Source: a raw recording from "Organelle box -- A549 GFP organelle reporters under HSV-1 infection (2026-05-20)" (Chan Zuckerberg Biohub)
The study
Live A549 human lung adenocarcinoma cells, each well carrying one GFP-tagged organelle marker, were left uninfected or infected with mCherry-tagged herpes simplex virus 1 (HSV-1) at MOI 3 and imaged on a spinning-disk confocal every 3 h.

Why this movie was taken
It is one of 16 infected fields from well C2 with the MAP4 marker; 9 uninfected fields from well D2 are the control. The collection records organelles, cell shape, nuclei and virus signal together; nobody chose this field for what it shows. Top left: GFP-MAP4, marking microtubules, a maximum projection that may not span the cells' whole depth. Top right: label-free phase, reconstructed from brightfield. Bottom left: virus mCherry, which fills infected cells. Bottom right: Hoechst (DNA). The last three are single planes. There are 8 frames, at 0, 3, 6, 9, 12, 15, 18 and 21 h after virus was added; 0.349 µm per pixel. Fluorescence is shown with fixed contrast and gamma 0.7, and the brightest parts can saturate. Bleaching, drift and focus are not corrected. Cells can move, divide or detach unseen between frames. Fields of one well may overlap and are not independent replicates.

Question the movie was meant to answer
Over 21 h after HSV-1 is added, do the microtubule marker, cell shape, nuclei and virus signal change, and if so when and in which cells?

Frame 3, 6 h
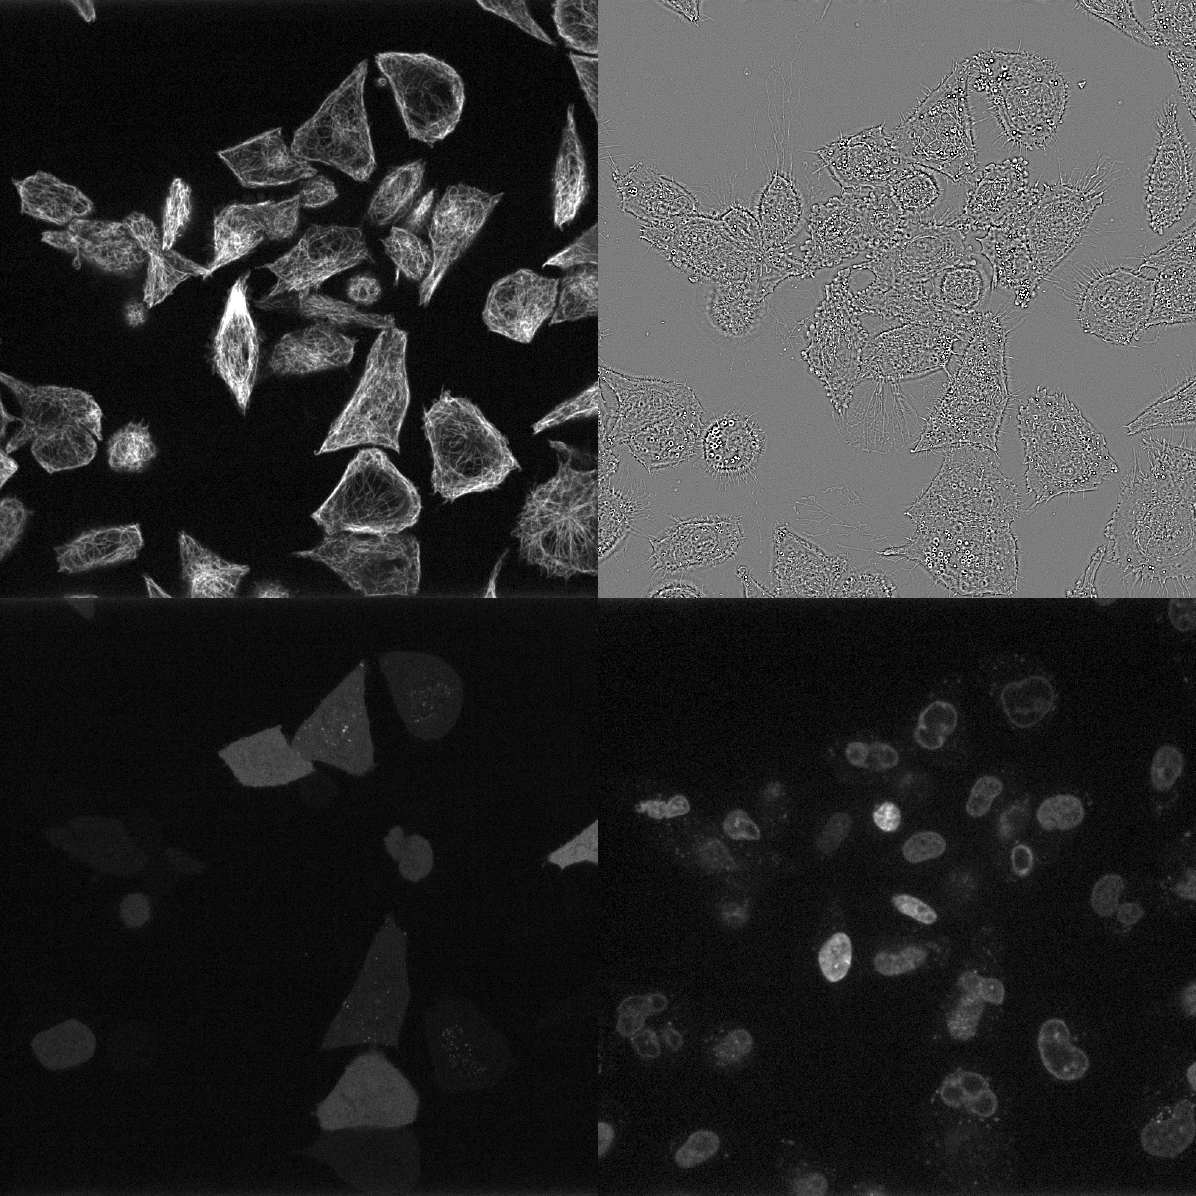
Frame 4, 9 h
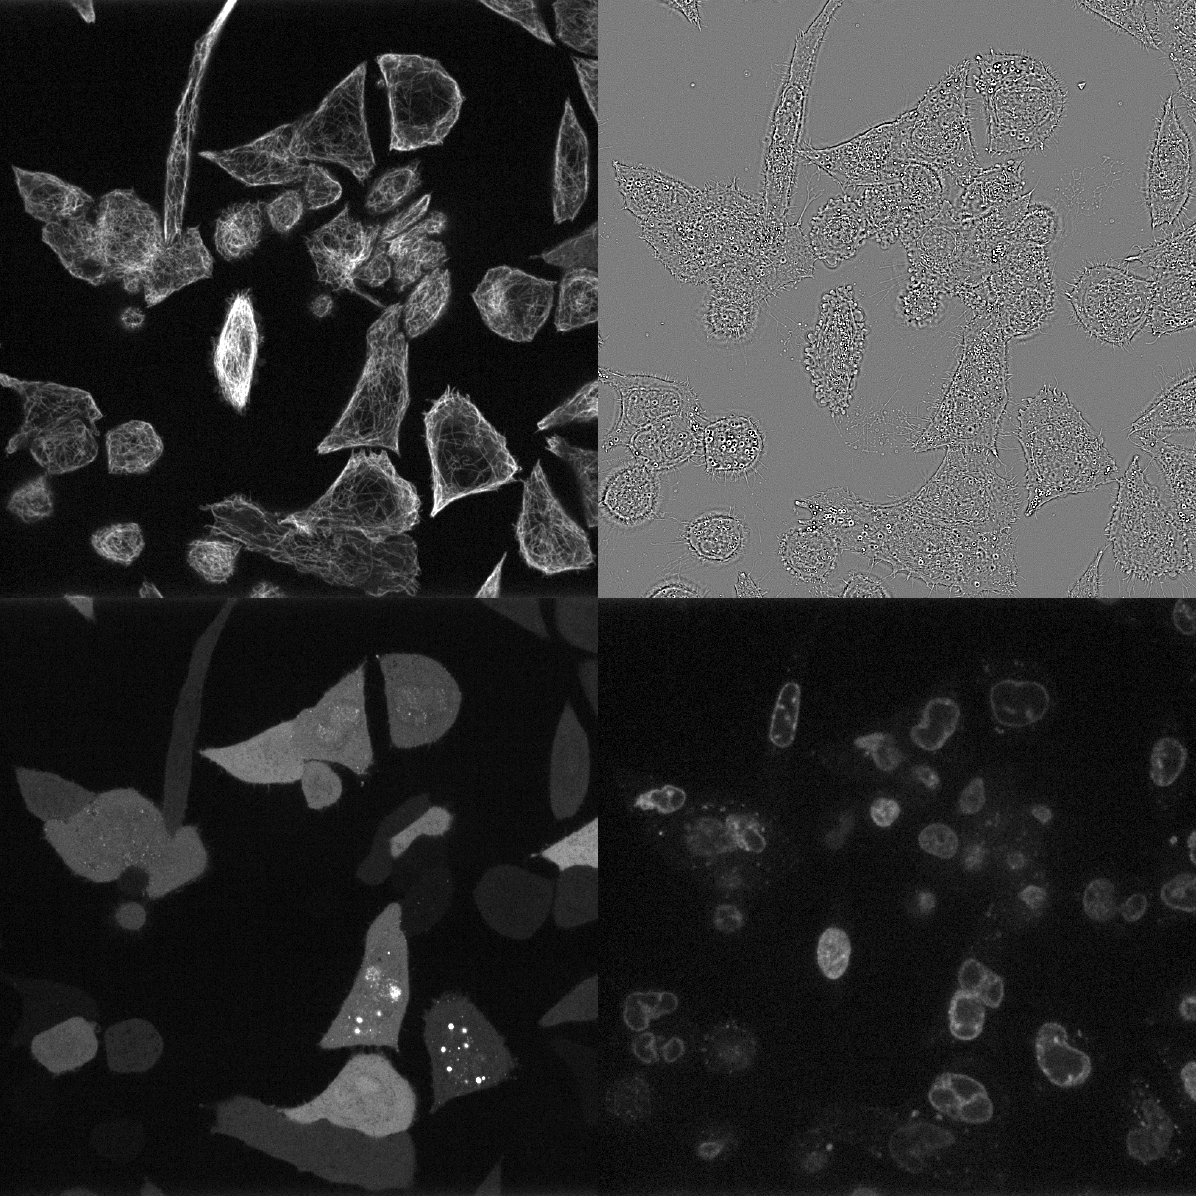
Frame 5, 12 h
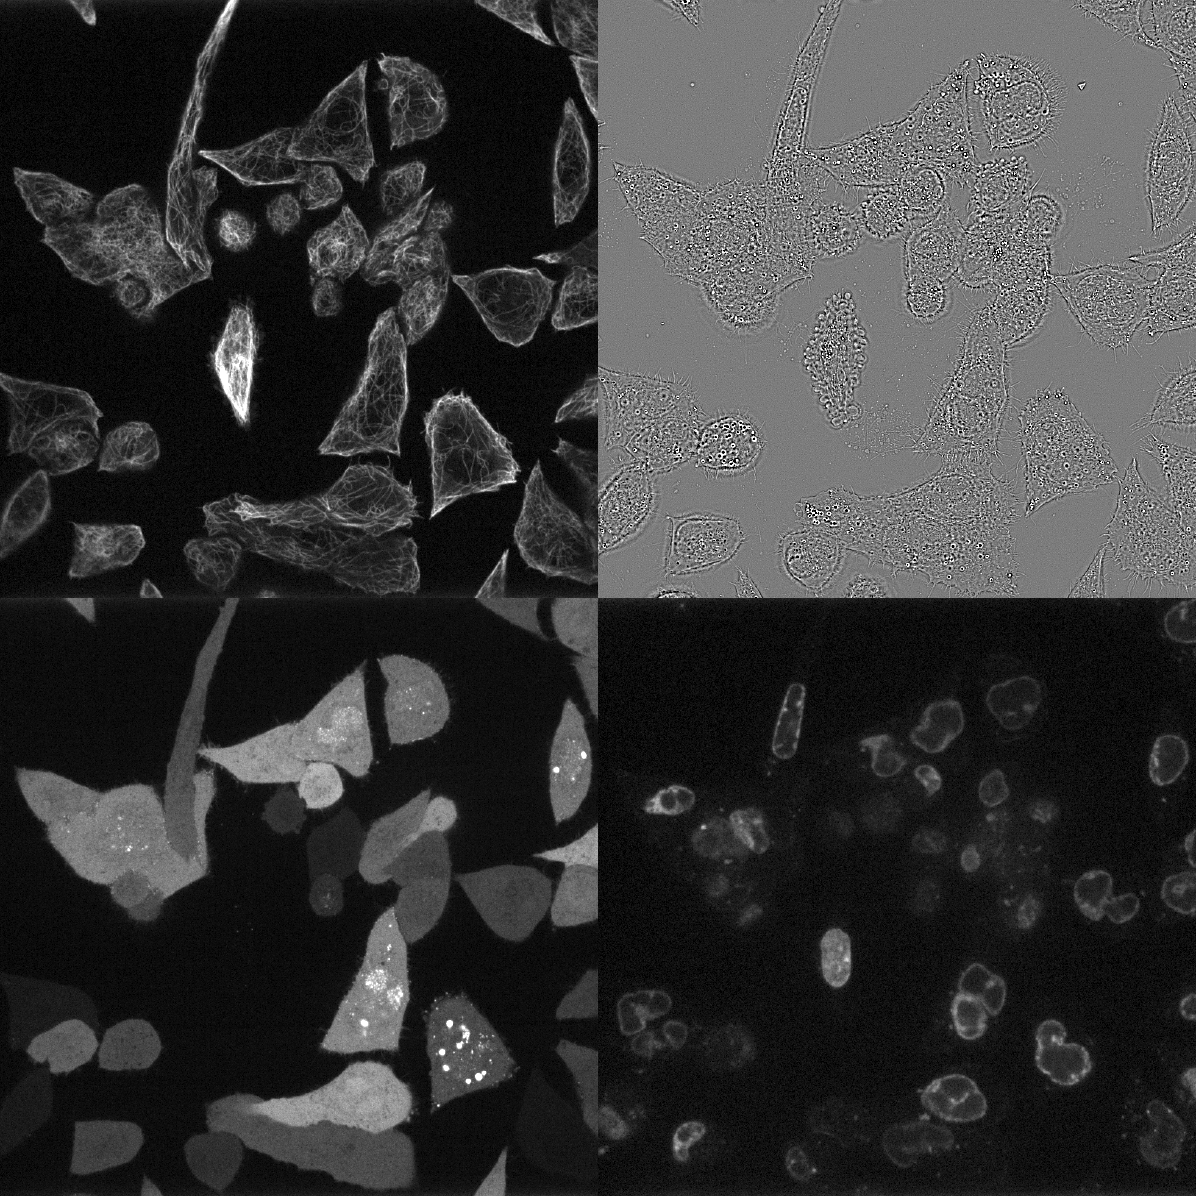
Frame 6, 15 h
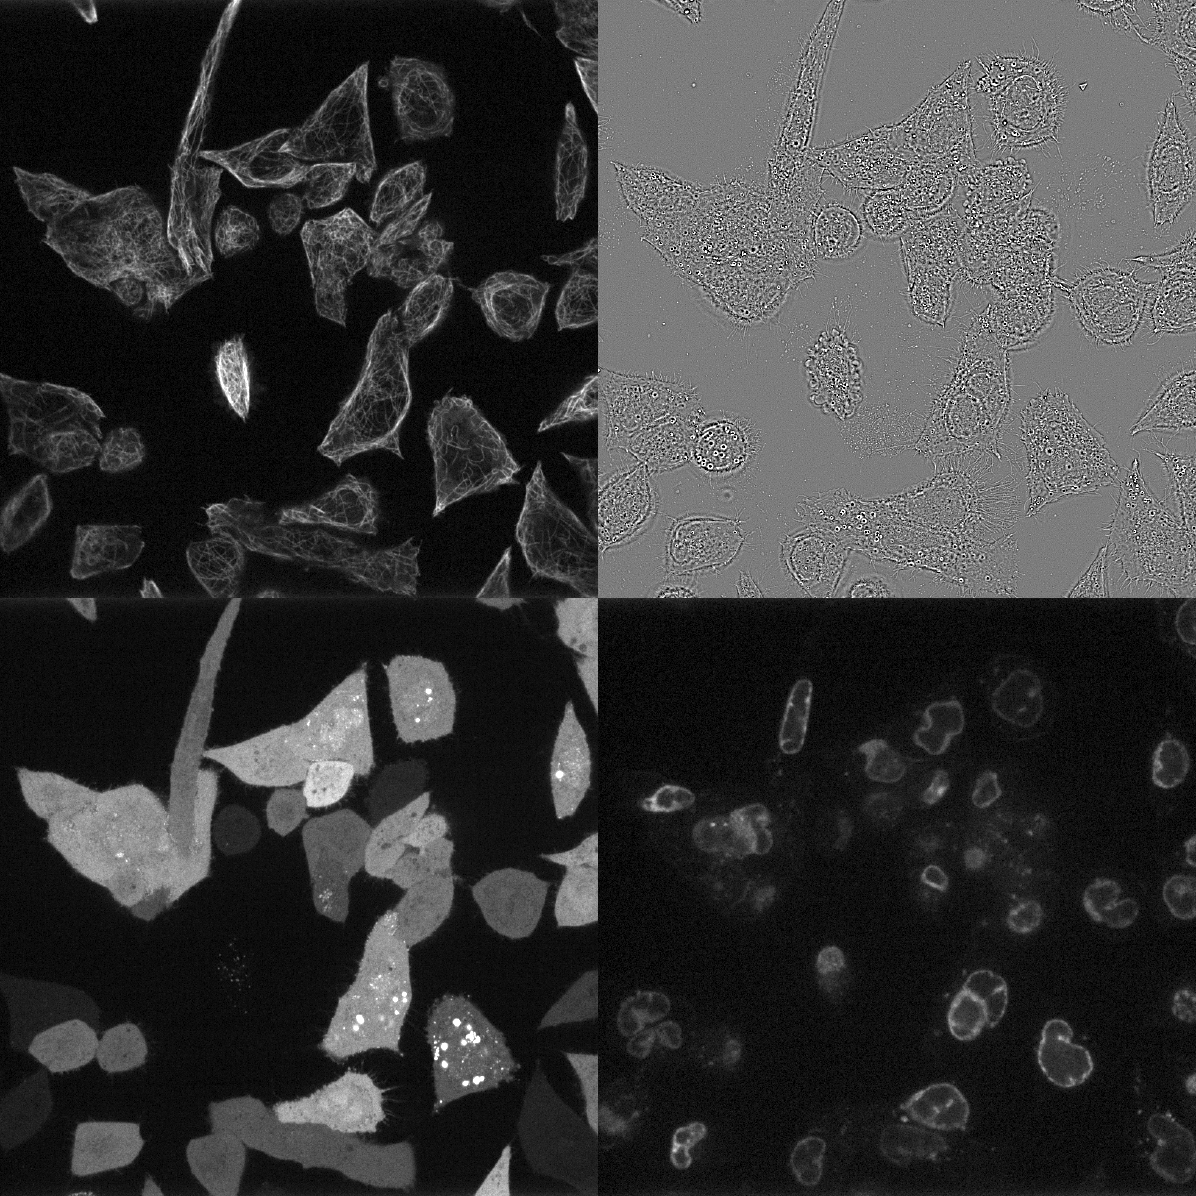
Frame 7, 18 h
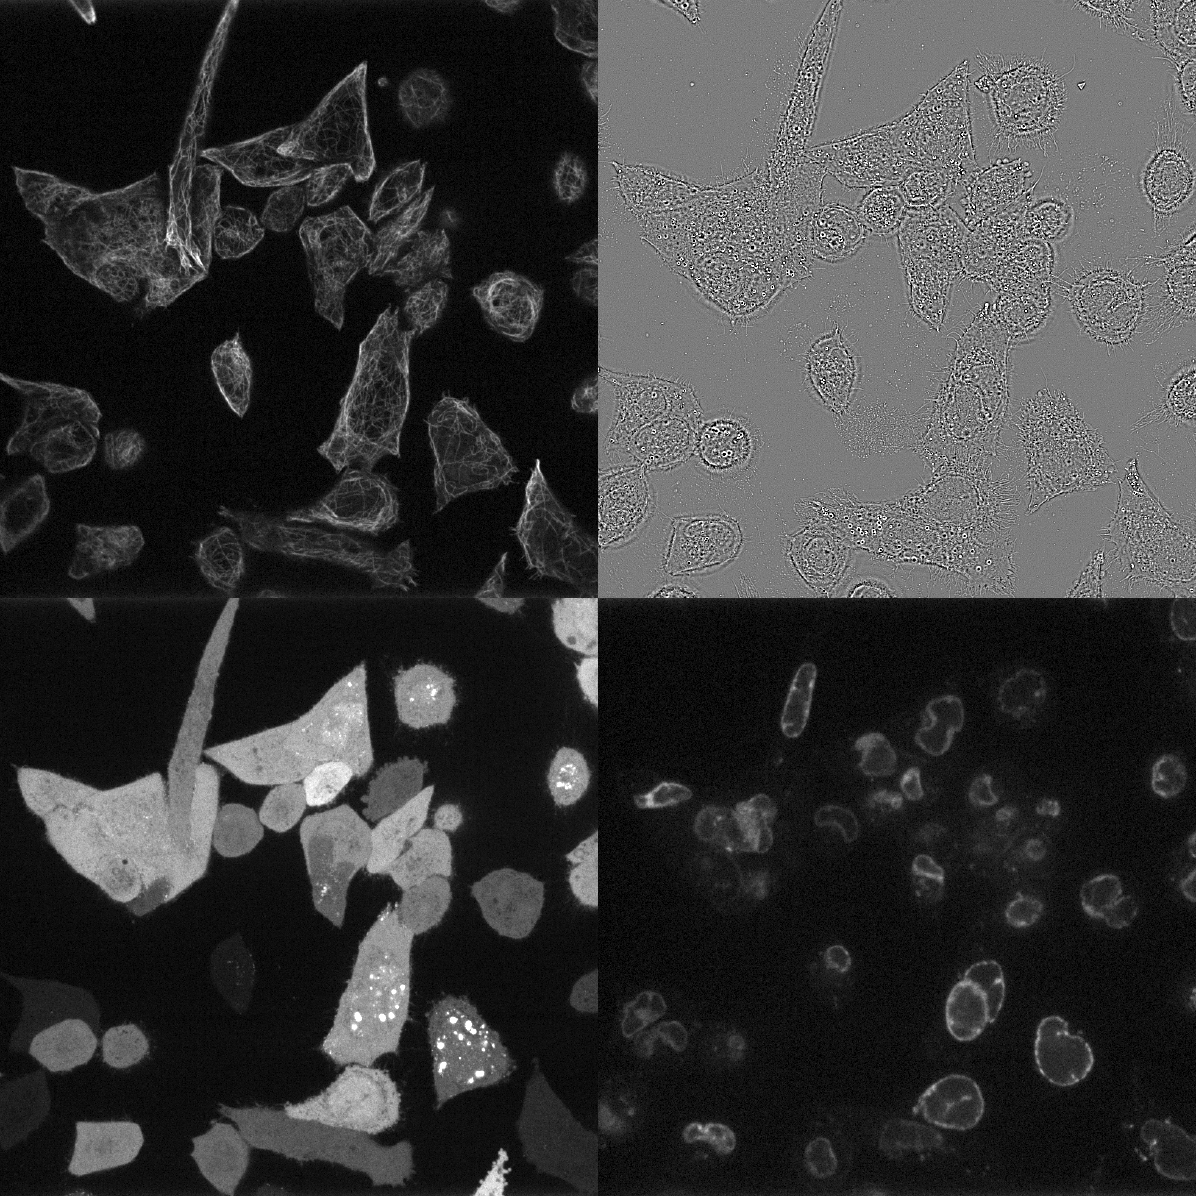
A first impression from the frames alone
Large, mostly nuclear mCherry bodies form independently of the diffuse mCherry level. Seen: this cell keeps one of the dimmer cytoplasms through 21 h yet gathers the most bright bodies, while the bright upper lens-shaped and left-island cells have few. The central triangular cell has both bodies and bright fill, so the two signals are not simply opposites. Inference: the signal has two pools, soluble and assembled, and cells differ in the partition. A tagged structural protein condensing in the nucleus could explain it, possibly depleting the soluble pool, but the tag is not stated.

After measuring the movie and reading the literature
Viral nuclear clumps not set by diffuse brightness
In roughly a fifth of infected cell nuclei at 9 h, the virus's red label gathers into bright spots inside the nucleus, about as often in dim as in bright cells, but by 21 h bright cells have such spots somewhat more often.

The reader's claim needs three tests: that the bodies are nuclear, that they are unrelated to the diffuse signal across many cells, and that the tag is structural. The first passes in the focal cell. The second passes at 9 h and weakens by 21 h. The third cannot be run, as the tag is not named.

Viral mCherry fills infected cells evenly and in some also forms bright bodies. In the reader's cell the nucleus holds 8 faint grains at 6 h and larger round bodies from 9 h, many near the marginated chromatin. At 9-21 h about 17-20% of its in-plane signal is in bodies, with the brightest pixels clipped, and 82-99% of body signal lies inside the nucleus. It carries the highest body load of all measured nuclei at four of five times from 9 h, while its diffuse level is middling, 35th-59th percentile. The cell below is brighter and has no body in 6 of 6 frames.

Across four infected fields, all from one well, bodies occur in 12 of 68 nuclei at 9 h, equally in dim, middle and bright thirds: 4/23, 4/21, 4/24. At 21 h the thirds are 2/25, 5/25 and 12/25, and body fraction rises with total signal (rho 0.35, p 0.002). This is the reader's own refutation criterion, met weakly and late. Some of it is texture in bright cells, since mirror-image dark objects also increase there, but a weaker trend remains at a stricter threshold. I withdraw my earlier statement that independence holds throughout, which rested on a threshold that penalised bright cells. Small bodies are missed in all cells.

Two pools of label are seen; their cause is inferred. A tagged capsid protein is the likely reason. Depletion of the soluble pool is unproven: the focal cell was already dimmer at 6 h, before bodies held more than 2% of its signal. Body status tends to persist, but 5 of 27 chained nuclei had a body in one frame only.

The nearest work opened, PMC3432071, already shows nuclear aggregates of tagged VP26 from 6 h in a subset of cells, often without capsids, and calls early ones non-physiological. What remains is a per-cell comparison with the diffuse pool in live A549 cells. The data are a single plane, so no projection made the bodies, but clipping and plane choice distort counts. Naming the stock's tag, unsaturated z-stacks, and capsid staining with electron microscopy would decide.

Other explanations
1. Tag-induced aggregates of capsid protein versus capsid-rich assembly sites: a sub-question of the main explanation, not separable here; large size by 9 h leans to aggregates (60:40, inference from PMC3432071).
2. Mixed stock or co-infection (structural fusion plus soluble or cleaved mCherry): predicts body-free cells at any brightness and fairly stable status. Not excluded, 15-20%.
3. Infection stage or late-protein dose: for, 9 of 43 body-free nuclei gained bodies between 9 and 12 h, and presence and fraction rise with brightness by 21 h; against, no relation at 9 h, and the cell below has replication-type areas and no bodies. Likely a contributor, 35%.
4. Single-plane sampling misses bodies: lowers all counts and adds false status changes; weak as sole cause (10%) given the cell below in 6 of 6 frames.
5. Cytoplasmic vesicles: rejected for the focal cell at 6-9 h (99-100% nuclear); some late bodies at or beyond the rim may be cytoplasmic.
6. Fill of replication compartments by soluble mCherry: may explain broad nuclear patches in other cells, not round saturated bodies.
7. Processing: this is a single plane, not a projection or average; downsizing blurs small bodies, clipping caps large ones. Neither creates the bodies; both distort counts and fractions, and bright-cell texture contributes false bodies late.

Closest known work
NEAREST: PMC3432071 (passages opened). Same: fluorescent VP26 in HSV-1 gives individual, grainy and aggregate nuclei; with GFP-VP26 25% of nuclei had aggregates at 6 h and 70% at 10 h, so cells differ; red-tagged VP26 also aggregates, some strains late; depends on tag, cell type and stage; resemblance to assemblons is discussed; many aggregates lack capsids by EM; no ICP8 or PML in them. Differs: fixed Vero/RPE cells; I saw no per-cell comparison with the diffuse pool in the passages read. What is left as new: only that per-cell comparison, in live A549 cells, from one well.
PMC5773220 (passages opened): uses mCherry-VP26 HSV-1; says VP5 and VP26 cannot enter the nucleus alone, a possible reason for a diffuse pool. Partition not reported in the passages read.
PMC12153267 (passages opened): virion production only above a threshold of late protein. Partly like our 21 h trend; different reporter and readout.
PMC7948757 (passages opened): live eYFP-VP26/gM-mCherry; timing of capsid egress.
PMC2346754, PMC2395178 (tried, not in the open collection): cited in PMC3432071; not read.
PMC3033373 (abstract only): VZV capsids in PML cages; different virus.

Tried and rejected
Whole-cell segmentation: merged neighbours and marked borders as bodies; its 15 h negative correlation (-0.40) dropped. Relative-threshold result 'independent at all times': withdrawn after the fixed-threshold test. Looser nuclear mask overstated nuclear share at most late times (0.93-0.97 against 0.82-0.88 at 15-21 h). Stable per-cell state: weakened. Frame-to-frame status is associated (body to body 11/12, 19/25, 22/23, 20/24), but used the relative threshold, and of 27 chains over 9-21 h 11 never had a body, 11 had one in at least 3 frames, and 5 had one in a single frame only. Nuclear size as predictor: not significant (p 0.054-0.53). Nuclei at successive times are the same cells; several tests and thresholds were run without multiplicity correction. Four of five allowed movies were opened; unopened folders on disk were not used.

